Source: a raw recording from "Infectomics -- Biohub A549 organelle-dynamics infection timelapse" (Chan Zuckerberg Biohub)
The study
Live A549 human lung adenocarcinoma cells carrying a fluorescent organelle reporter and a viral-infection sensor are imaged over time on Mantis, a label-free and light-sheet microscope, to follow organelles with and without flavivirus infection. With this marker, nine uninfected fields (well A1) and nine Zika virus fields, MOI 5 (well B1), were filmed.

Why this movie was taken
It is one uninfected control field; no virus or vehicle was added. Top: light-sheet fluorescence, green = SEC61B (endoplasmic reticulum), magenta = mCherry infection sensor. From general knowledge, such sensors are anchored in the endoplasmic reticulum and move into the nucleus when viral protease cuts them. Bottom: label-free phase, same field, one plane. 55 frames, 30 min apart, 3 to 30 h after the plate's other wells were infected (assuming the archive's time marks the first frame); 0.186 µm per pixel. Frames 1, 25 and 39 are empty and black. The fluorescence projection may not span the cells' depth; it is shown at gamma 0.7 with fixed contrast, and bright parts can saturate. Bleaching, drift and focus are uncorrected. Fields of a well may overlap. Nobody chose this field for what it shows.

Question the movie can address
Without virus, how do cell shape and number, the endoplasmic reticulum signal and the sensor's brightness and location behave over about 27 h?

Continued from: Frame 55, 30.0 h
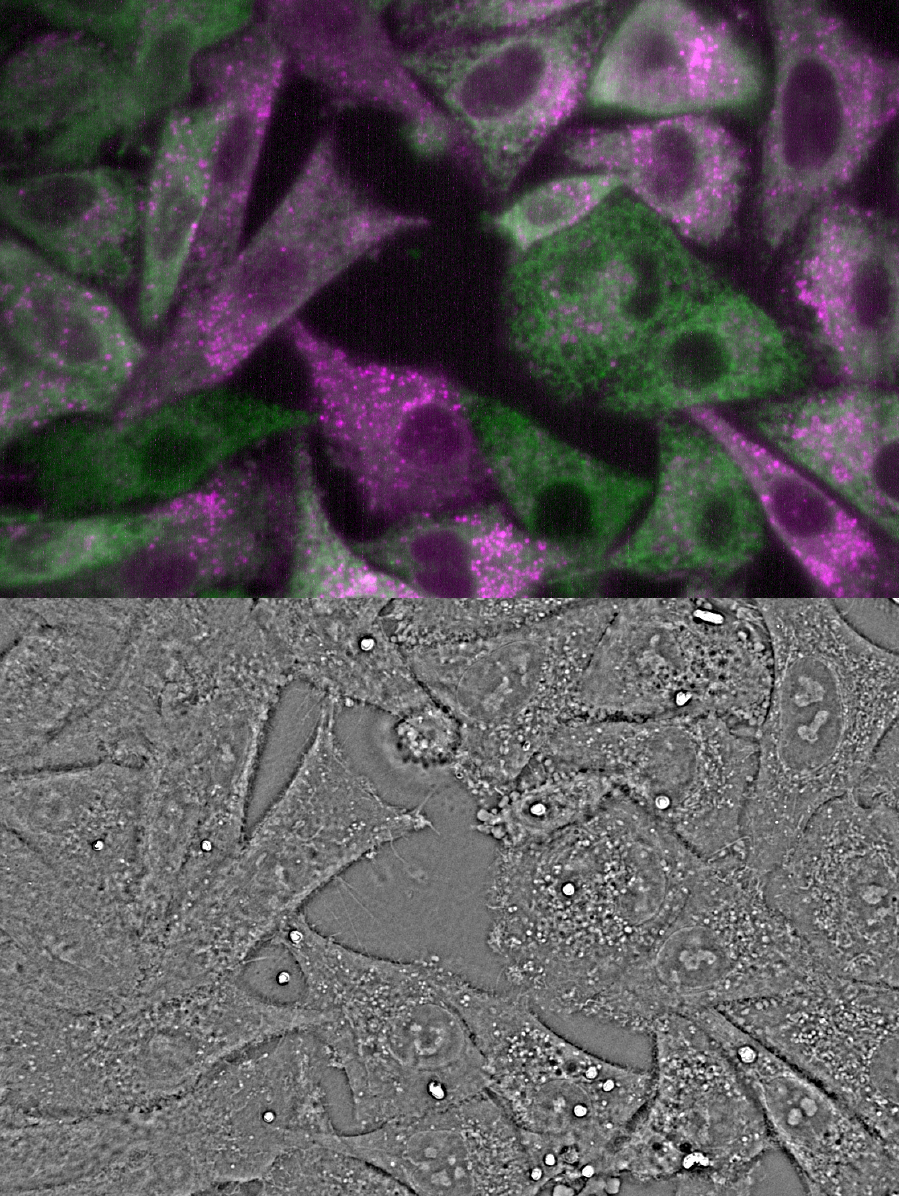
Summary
These uninfected A549 cells proliferate and migrate in a loose sheet. They round up to divide, briefly bare substrate, then re-spread by ruffling. About fourteen probable divisions occur, some only inferred at field edges. The clearest are across the gap (9.0-9.5 h), in the SEC61B-bright pair (11.5-13.0 h), the triangular cell (15.5-16.0 h), the vesicle-rich cell (18.5-19.5 h) and two neighbours (25.5-26.0 h). The ER forms a perinuclear mesh in interphase. In several mitotic cells it layers around a probable chromosome zone, and the mesh is back as daughters flatten. One division apparently fails by 14.0 h, leaving a cell with two kidney-shaped nuclei (16.5 h) that stays undivided to 30.0 h. Sensor puncta reposition with the cell cycle and migration: they flank mitotic zones and lead the nucleus in the triangular cell's migrating daughter (17.5-25.5 h). The gaps never fully close, because contacts keep breaking as others form. One rounded presumed daughter (28.5-30.0 h) has an uncertain fate.

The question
The movie answers largely. Shape and number are clear: cells cycle between spread, rounded and migratory forms and become more numerous in view (3.5, 15.5 and 30.0 h), although migration across the field edge prevents a growth rate. ER organisation stays mesh-like outside mitosis. The brightest SEC61B signal falls by about 40% between 3.5 and 10.5 h, before the bright pair divides, and does so almost identically in two other control fields and a Zika field. Bleaching or another plate-wide imaging change therefore explains it better than dilution or ER loss. Sensor puncta and haze brighten from about 24 h, but so does SEC61B, at the same time in the other control fields, so this too is probably imaging. Nuclear mCherry stays at about 0.4-0.8 of the perinuclear level in most nuclei, even after division. In one Zika field examined the ratio starts similar (about 0.7 at 8.0 h), exceeds 1 in the measured nuclei by 12.5 h and reaches 2-3 by 26.5 h. The sensor therefore can report cleavage, and its absence here is informative, although the fields of one well are not independent replicates.

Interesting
1. The SEC61B-bright mother carried ER strands across its nucleus (9.0-11.0 h), its daughters' nuclei re-formed as paired lobes (12.0 h), and the daughters apparently re-fused (14.0 h). A nuclear-envelope fold or a chromatin bridge might have predisposed it to failure. Failure is fairly likely; the link is speculative, and weakened by an edge cell that carried a similar strand (11.0-11.5 h) yet probably divided normally. Imaging DNA, lamin and membrane markers in 3D would test whether folded nuclei fail more often.

2. Daughters inherit organelles unequally: low-index vacuoles at 13.0 h and sensor puncta at 16.0 h. Their position at division may set each daughter's endolysosomal load. I am moderately confident, since single-plane phase and the fluorescence projection may miss organelles. Volumetric tracking with LAMP1 and dextran would measure the partition and identify the vacuoles.

3. The sensor is mostly in puncta rather than the ER pattern expected. Lysosomal mCherry, perhaps after ER turnover, is probable, since mCherry stays fluorescent in lysosomes and can be cut free of its partner there (PMC3931630); autofluorescence remains possible. This pool, with the faint nuclear mCherry present from the start, could mask weak cleavage. LysoTracker, sensor-free cells, and autophagy or lysosomal-protease inhibition would separate the sources.

